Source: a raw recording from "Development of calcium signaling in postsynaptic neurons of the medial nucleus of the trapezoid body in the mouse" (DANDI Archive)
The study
The authors image calcium in MNTB neurons, glycinergic auditory brainstem relay cells each driven by a giant glutamatergic synapse (calyx of Held). Slices come from mice aged one day to three weeks, spanning hearing onset (about day 12), and receive receptor agonists or trains of electrical stimuli.

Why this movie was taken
It is one of many recordings made to compare ages and receptors, not selected for what it shows. NMDA was applied to a slice from a female mouse at postnatal day 21; application time and dose are not stored. Widefield GCaMP fluorescence brightens as calcium rises. Left: fluorescence, not corrected for bleaching, fixed contrast. Right: dF/F against the first 40 s, with a rough linear bleaching correction by region up to the last 40 s (black -4.8%, dark grey no change, white +14.3%); background is not subtracted. Every second raw frame is shown, about 6 s apart, from 0 to 595 s; pixels are binned 4x4. Scale is not recorded; the picture may be rotated or mirrored. Motion is uncorrected: paired light and dark edges suggest movement, slowly darkening cells may be bleaching, and bands or uniform shifts may be optical.

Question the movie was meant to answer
Does fluorescence in MNTB cells change during a recording with NMDA at this age and, if so, when and in which cells?

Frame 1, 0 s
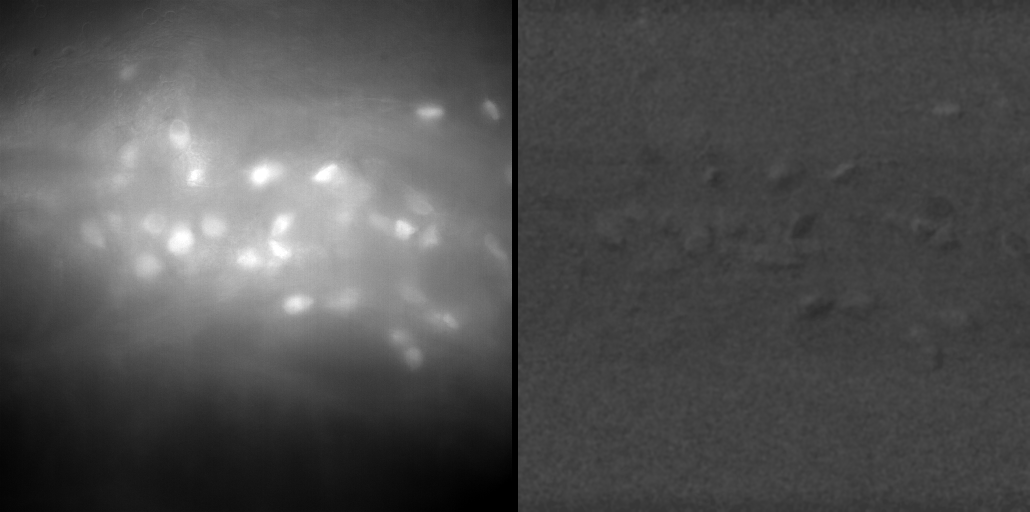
The principal neurons of the MNTB are at rest or close to it, since no cell body stands out in dF/F from its own 40 s baseline beyond faint paired light and dark edges, which suggest slight tissue movement. Roughly two dozen GCaMP-filled somata lie scattered through the nucleus, compact and rounded to oval. Their brightness differs widely, but that could reflect indicator expression and depth as much as resting calcium. One soma has a brighter rim around a paler centre, probably cytoplasmic indicator around a nucleus. The haze between cells probably combines out-of-focus cells and neuropil.

In the intact brainstem, each neuron is driven by a calyx of Held from a globular bushy cell of the opposite cochlear nucleus, and relays precisely timed spikes as glycinergic inhibition, including to the superior olive. Fast AMPA receptors carry most of this drive in mature cells. How much NMDA receptor current survives hearing onset is debated: a developmental decrease has been reported, but so have NMDA currents that persist in mature mouse and rat MNTB with faster decay and more GluN2C (both views cited in PMC5541344, PMC4929335). At P21, NMDA therefore asks how much of that calcium route remains. Agonist could admit calcium through the receptors themselves, and depolarization could recruit voltage-gated calcium channels, while magnesium block, strong potassium conductances and calcium buffering would limit the rise. A small or patchy response is plausible.

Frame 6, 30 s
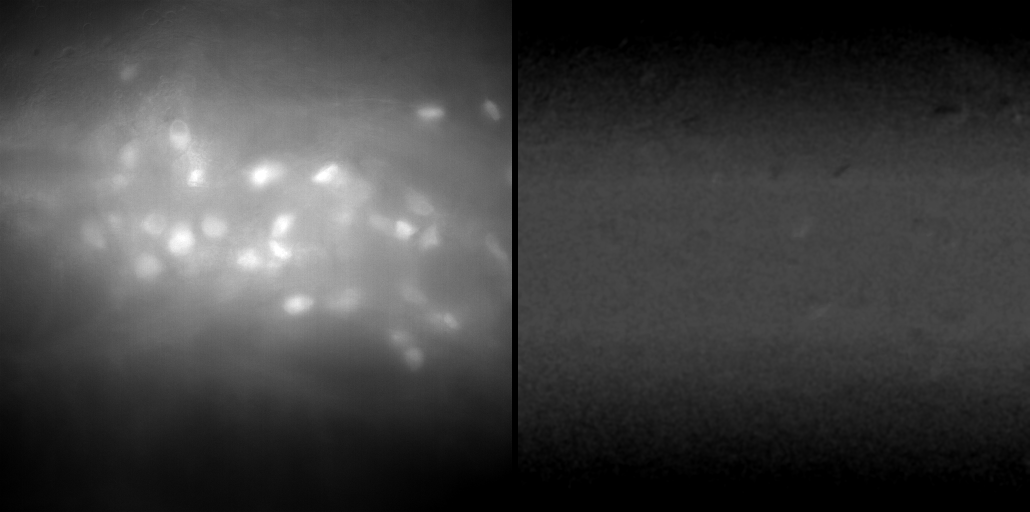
The MNTB neurons still appear to be at rest: over these 30 s no soma shows a calcium rise that stands clear of its surroundings, and the same cells keep their relative brightness in the raw fluorescence. Two central somata drift from slightly darker to slightly lighter than their baseline, but the change is faint and gradual, and since this stretch is itself the baseline, slow tissue movement or focus drift explains it at least as well as calcium entry. Thin dark edges on a few cells also fit movement.

The strong dF/F loss at 24 and 30 s forms straight bands across both margins, through tissue with few or no labelled cells, so it is probably optical rather than a fall in calcium.

Nothing yet indicates NMDA receptor opening. Either agonist has not reached the cells, or any early influx is too small for somatic GCaMP to report; these frames cannot separate the two.

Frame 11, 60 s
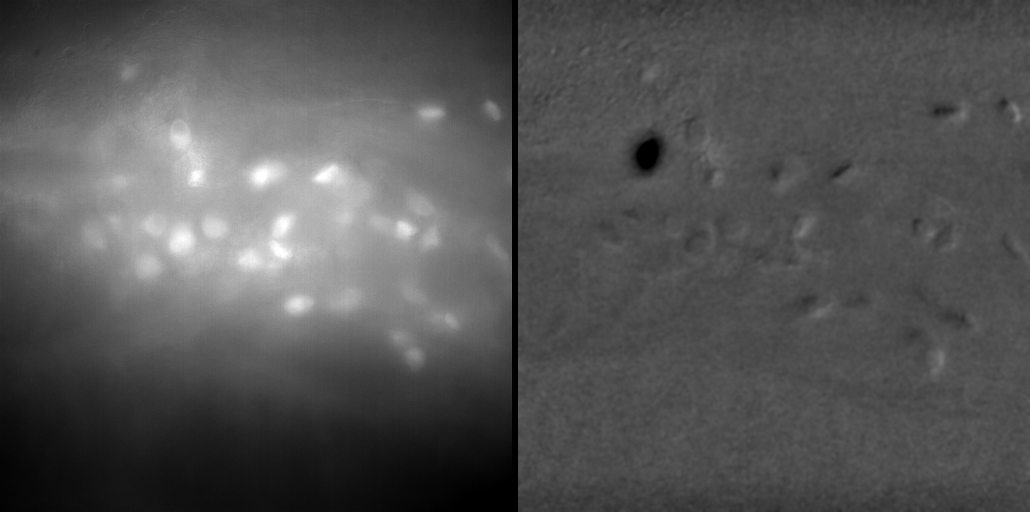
One MNTB cell, in the group beside the pale-centred soma, has lost its GCaMP, most likely because its membrane failed and the indicator leaked into the tissue around it. The cell brightened very slightly at 36 s, lost about half of its signal above its surroundings by 42 s and nearly 90% by 48 s, and had none left by 60 s, while its neighbours kept theirs. As the soma dims, a faint light halo about 1% above baseline appears close around it at 42 s, and has spread outward through the tissue by 48 and 54 s. Escaping indicator diffusing away would do this, possibly fluorescing more strongly in high extracellular calcium, whereas a sudden calcium fall, bleaching or a focus shift should leave no spreading halo. The slight brightening just before could be a brief calcium influx as the membrane gave way. Injured cells in slices can fail like this, and whether NMDA contributed cannot be told.

The other neurons show no convincing calcium rise. Their light and dark edges strengthen gradually and mostly in pairs, so the tissue is probably shifting; this includes the lighter central and lower somata. The margin bands lift together by 60 s, supporting an optical origin.

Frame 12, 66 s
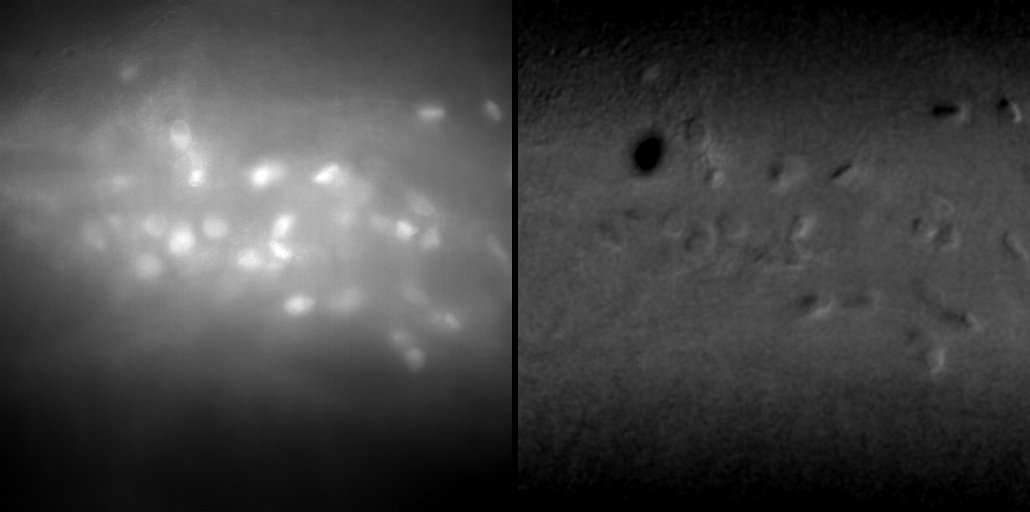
The MNTB neurons still show no calcium response over these 6 s: no soma brightens as a whole, and the surviving cells keep their relative GCaMP brightness. Several cells now have slightly stronger dark edges on one flank and light edges on the opposite flank, mostly in the same sense from cell to cell. Calcium entering through NMDA receptors should instead lift most of a soma, so continued slow movement of the slice is the better reading.

The neuron that lost its signal has not recovered, about 18 s after most of it vanished, as expected if its cytosolic indicator escaped rather than its calcium briefly dipping.

The dF/F loss at both margins has returned, again spanning tissue with few or no labelled cells. Its coming and going supports an optical cause, and it could hide a small rise in the outermost neurons.

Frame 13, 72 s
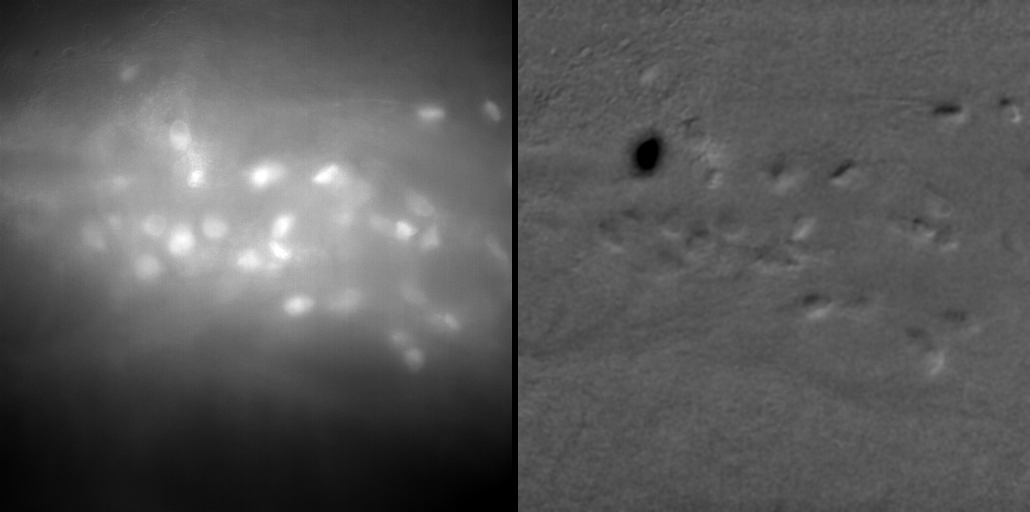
The MNTB neurons still show no calcium rise that can be separated from movement. The paired edges turned together: at 66 s many somata were darker on one side and lighter on the other, and by 72 s the pairs lie roughly at right angles to that, while those on the outermost elongated cell have nearly vanished. Calcium entry would not reorient edges in many cells at once, so the slice has jumped slightly in a new direction, by only a few hundredths of a soma width. One central soma and a small one near the margin now look lighter across more of their area, as does a patch beside the pale-centred cell, but these changes are weak and could be the same displacement.

The whole field is lifted at 72 s, to nearly 2% above baseline in labelled tissue and in margins with few cells alike. Such a uniform lift, arriving with the jump, is probably optical rather than calcium entering neurons and neuropil together, and no outer soma rises above it as the margins clear.

The neuron that lost its GCaMP signal remains dark, so its loss has now lasted about 24 s. NMDA may not have arrived, or any calcium entry is still below what somatic GCaMP can report here.

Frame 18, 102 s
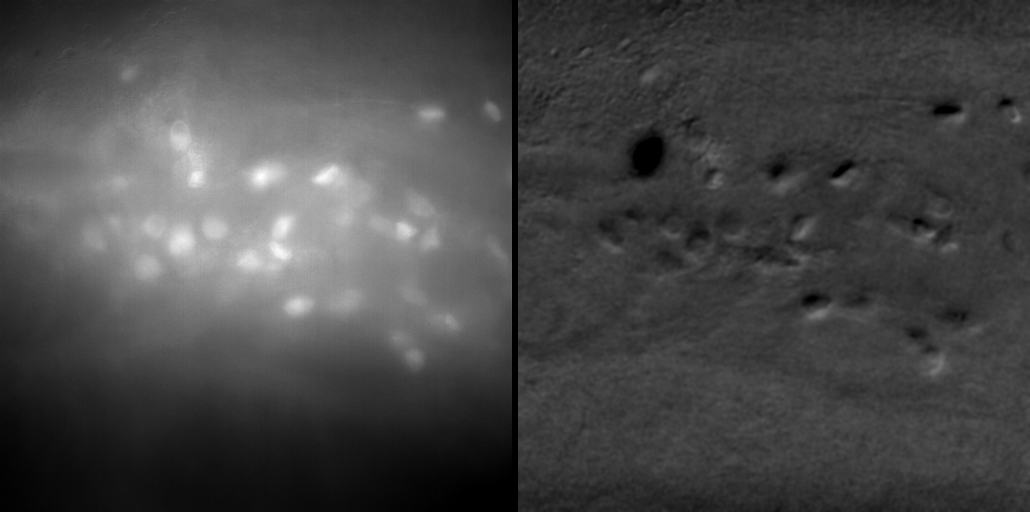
The MNTB neurons still show no calcium rise 102 s into the recording. Over these 30 s dF/F instead sinks smoothly across the whole field, including tissue with few labelled cells, so the drop is probably optical or residual bleaching rather than a shared fall in calcium. The dark flanks of many somata deepen while keeping the orientation they took by 72 s, as expected if the slice keeps creeping in one direction. Several cells in the central cluster are now slightly darker than their surroundings over more of the soma; defocus or bleaching of their GCaMP could do this, and a small fall in resting calcium cannot be excluded.

The central soma and the patch beside the pale-centred cell that looked lighter at 72 s have not brightened further, which weakens the case for calcium entry there. The neuron that lost its GCaMP stays dark after about 54 s, further favouring permanent loss. Its slightly wider dark outline probably reflects the field-wide dimming, not spreading damage.

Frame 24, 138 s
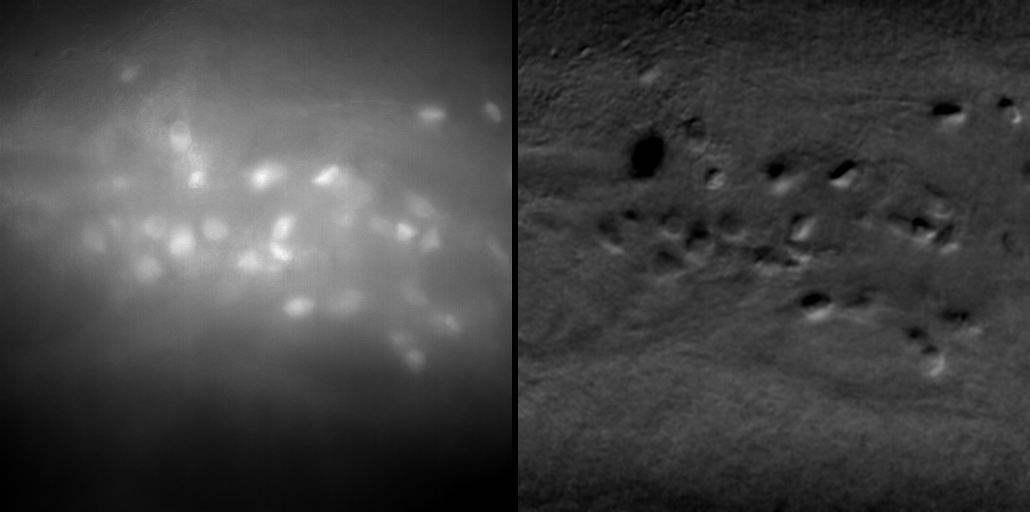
The MNTB neurons still show no calcium rise at 138 s. The light and dark flanks of many somata grow slowly stronger without turning, most clearly on the bright cell below the central cluster, so the slice is probably still creeping in the direction it took by 72 s. The light flanks brighten alongside their dark partners and never spread over a whole soma, which argues against calcium entry.

Several somata in the central cluster have darkened a little further across more of the cell body. The change is gradual and the surrounding tissue dims too, so bleaching or defocus explains it more easily than calcium extrusion, though a small fall in resting calcium remains possible.

The neuron that lost its GCaMP has now been dark for about 90 s, and no neighbour has followed it, so its loss still looks like an isolated failure rather than spreading excitotoxic injury. The margin dimming at 126 s clears by 132 s and partly returns, again probably optical.

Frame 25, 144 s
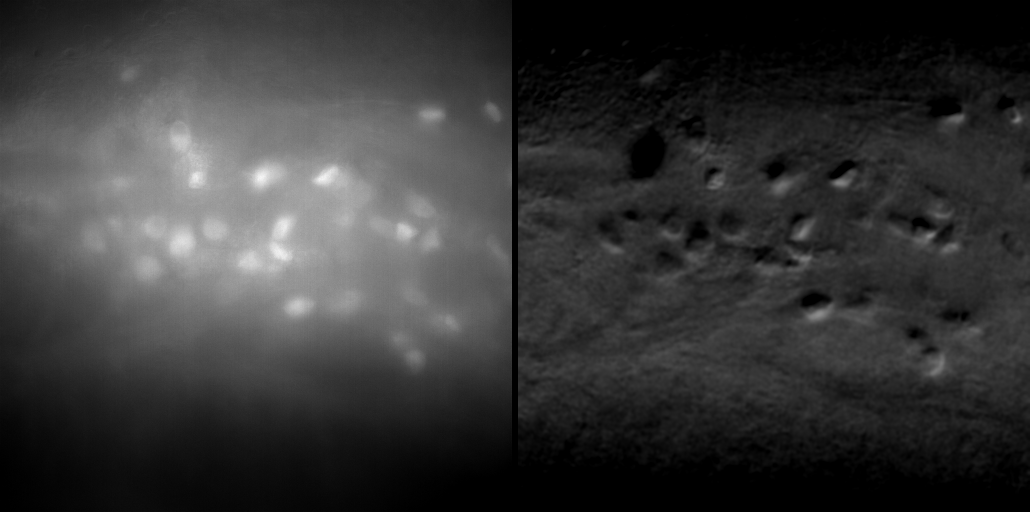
The MNTB neurons did not visibly change their calcium over these 6 s. The surviving somata keep their relative GCaMP brightness, and their light and dark flanks hold the same shape and orientation as at 138 s, including those on the bright cell below the central cluster. Slice movement was therefore negligible over this step, and no soma brightened as a whole, as calcium entry through NMDA receptors would predict.

The strong dF/F loss is again confined to both margins, where few or no labelled cells lie, while the central tissue dims only slightly. The outermost neurons near one margin darken with the tissue around them, so their dimming is probably the same optical fluctuation rather than a calcium fall, and a small rise there could be masked. The neuron that lost its GCaMP remains dark after about 96 s, and its neighbours still hold their indicator.

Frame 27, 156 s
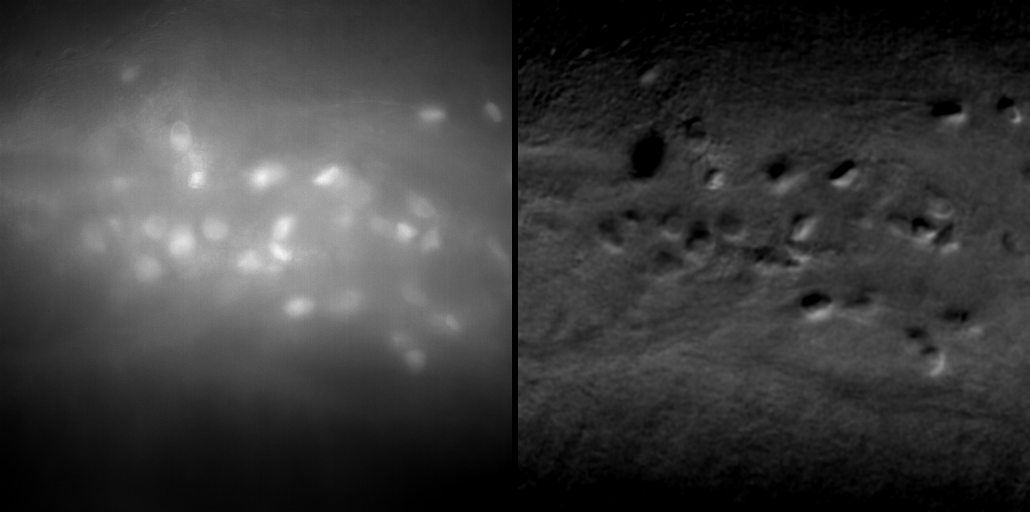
One MNTB cell, the small bright soma beside the pale-centred one, begins to brighten slightly. Between 144 and 156 s its GCaMP signal gains about 5% over its immediate surroundings, more than the frame-to-frame scatter of this cell, so a small calcium rise is possible; it is too small to separate firmly from refocusing. The other surviving somata keep their relative GCaMP brightness, and their light and dark flanks hold almost the same shape and strength, including the pale crescent on the lowest labelled cell. A crescent that stays on one flank fits a slice displaced earlier and now nearly still.

The isolated small soma near one margin looks slightly lighter, but the tissue around it recovers at the same time as both margins partly clear, so this is probably the optical fluctuation lifting rather than a response.

The neuron that lost its GCaMP has stayed dark for about 108 s, and no other cell has lost its signal. NMDA may be only now arriving, or may be present without raising calcium detectably in most cells.

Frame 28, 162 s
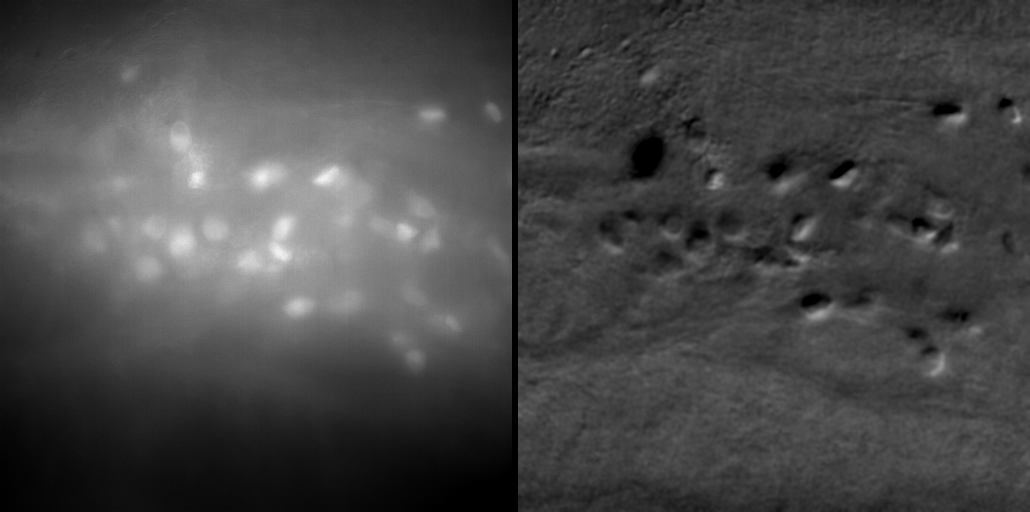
The small bright soma beside the pale-centred cell continues to brighten, so it may be taking up calcium: its GCaMP signal above the surrounding haze has grown by about 9% since 144 s, including a further step over these 6 s. No other MNTB neuron joins it.

Elsewhere dF/F rises back to near baseline along both margins. That recovery spans tissue with few or no labelled cells, while the other somata at the centre of the nucleus hardly change, so it is probably the optical fluctuation lifting again rather than calcium entering neuropil. The small soma's step is not part of it, because it exceeds the change in the tissue right around the cell.

With the margins clear, the outer neurons can be judged better, and none has a whole-soma rise that had been hidden. The isolated small soma near one margin does not pull further ahead of its surroundings as they recover. Other surviving somata keep their light and dark flanks almost unchanged, so the slice has barely moved.

The neuron that lost its GCaMP remains dark after about 114 s, untouched by the recovery around it, consistent with lasting loss of indicator.

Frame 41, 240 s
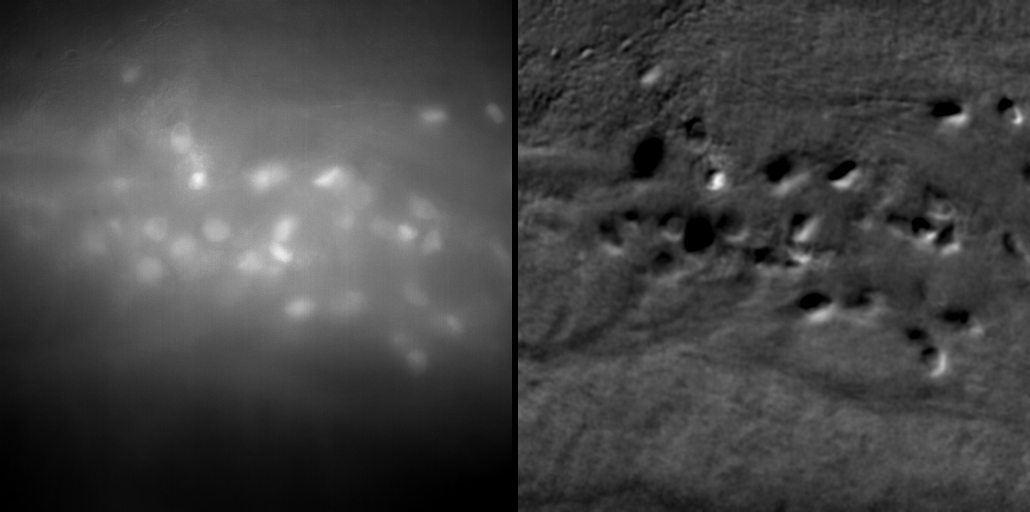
The small bright soma beside the pale-centred cell shows the clearest calcium-like rise so far. Its GCaMP signal above the surrounding haze climbs to about 29% over its 144 s level by 192 s, fastest between 174 and 180 s, then stays high to 240 s. Raw fluorescence rises although the tissue around it fades, and the light summed over an area wider than the soma rises too, so refocusing alone is a poor explanation. Retained NMDA receptor influx is plausible, but no other soma responds, so the link to NMDA is a guess. A slight lift of the haze before 180 s, under 1%, is no larger than the optical fluctuations.

A second MNTB neuron, a bright soma in the central cluster, abruptly loses GCaMP signal between 174 and 186 s, beginning in the same interval as the small soma's fastest rise. It keeps falling more slowly to about 204 s and stays low, with a dim soma still visible. Adjacent somata keep theirs, so bleaching or slice movement is unlikely. Membrane failure with escape of indicator is a good candidate, but no clear halo spreads from this cell, so a sustained calcium fall from a high resting level stays possible. It shows no preceding calcium surge, so NMDA toxicity is not established. Losses thus recur in separated cells.

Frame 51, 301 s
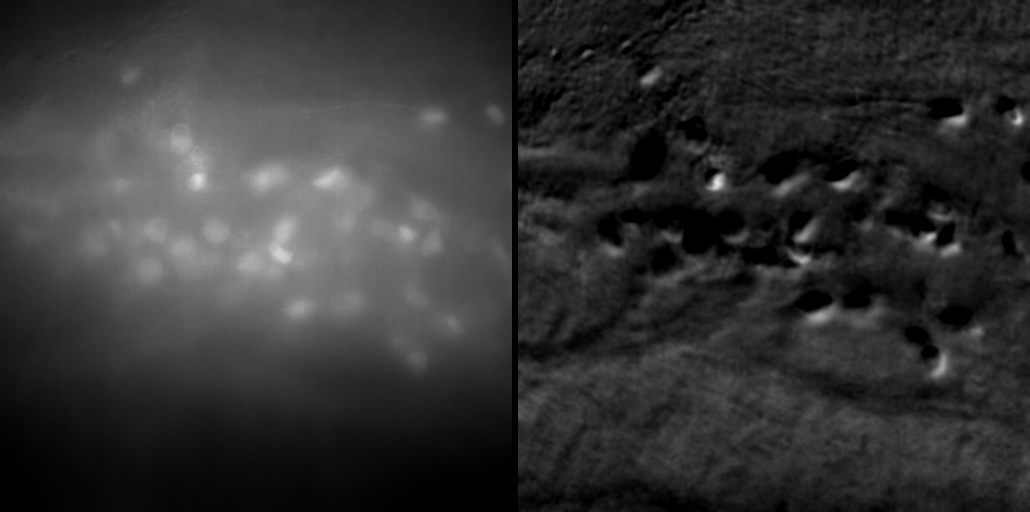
The MNTB neurons and the haze between them dim together after about 276 s, and the slice jumps as they do. The field first brightens by about 1% in dF/F up to 264-276 s, because raw fluorescence stops fading; it then falls by about 6% in the labelled band by 301 s, and less in poorly labelled tissue. Between about 264 and 294 s the tissue shifts by a few hundredths of a soma width, in the same direction as the jump at 72 s. A mechanical or focus disturbance is therefore the likeliest cause, perhaps from the perfusion, and unsubtracted background could make dim tissue appear to lose less. A shared fall in resting calcium, or acidification, which is known to dim GFP-based indicators, is not excluded but is not needed.

The small soma beside the pale-centred cell gains a little more up to 264 s, then loses about a tenth of its signal above the haze as the field dims. It stays brighter above its surroundings than before its rise, which fits sustained calcium in that cell with an optical loss on top. Both neurons that lost signal stay dark, and no third loses it abruptly.

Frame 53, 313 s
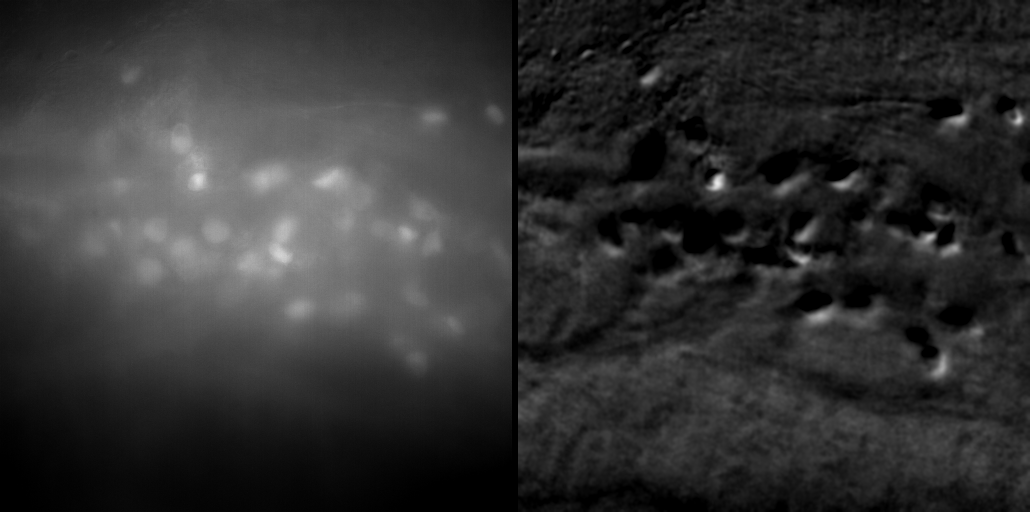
The MNTB neurons hold the dimmer state they reached by 301 s and show no new calcium rise over these 12 s. The somata and the haze between them neither recover nor visibly darken further, so the earlier fall was not a brief flicker. This lasting step still fits a small focus or illumination change, and a sustained drop in resting calcium or acidification remains possible. The small soma beside the pale-centred cell stays raised above its surroundings without climbing. If NMDA is present, it has not driven a calcium rise shared by the other cells.

The pale crescents on the lower neurons keep their shape and flank, so the slice has barely moved. At 307 s both margins lose dF/F strongly and by 313 s they regain it, with the central cells almost unaffected, again probably the optical fluctuation.

Both neurons that lost their GCaMP signal stay dark, and no other soma loses its signal abruptly.

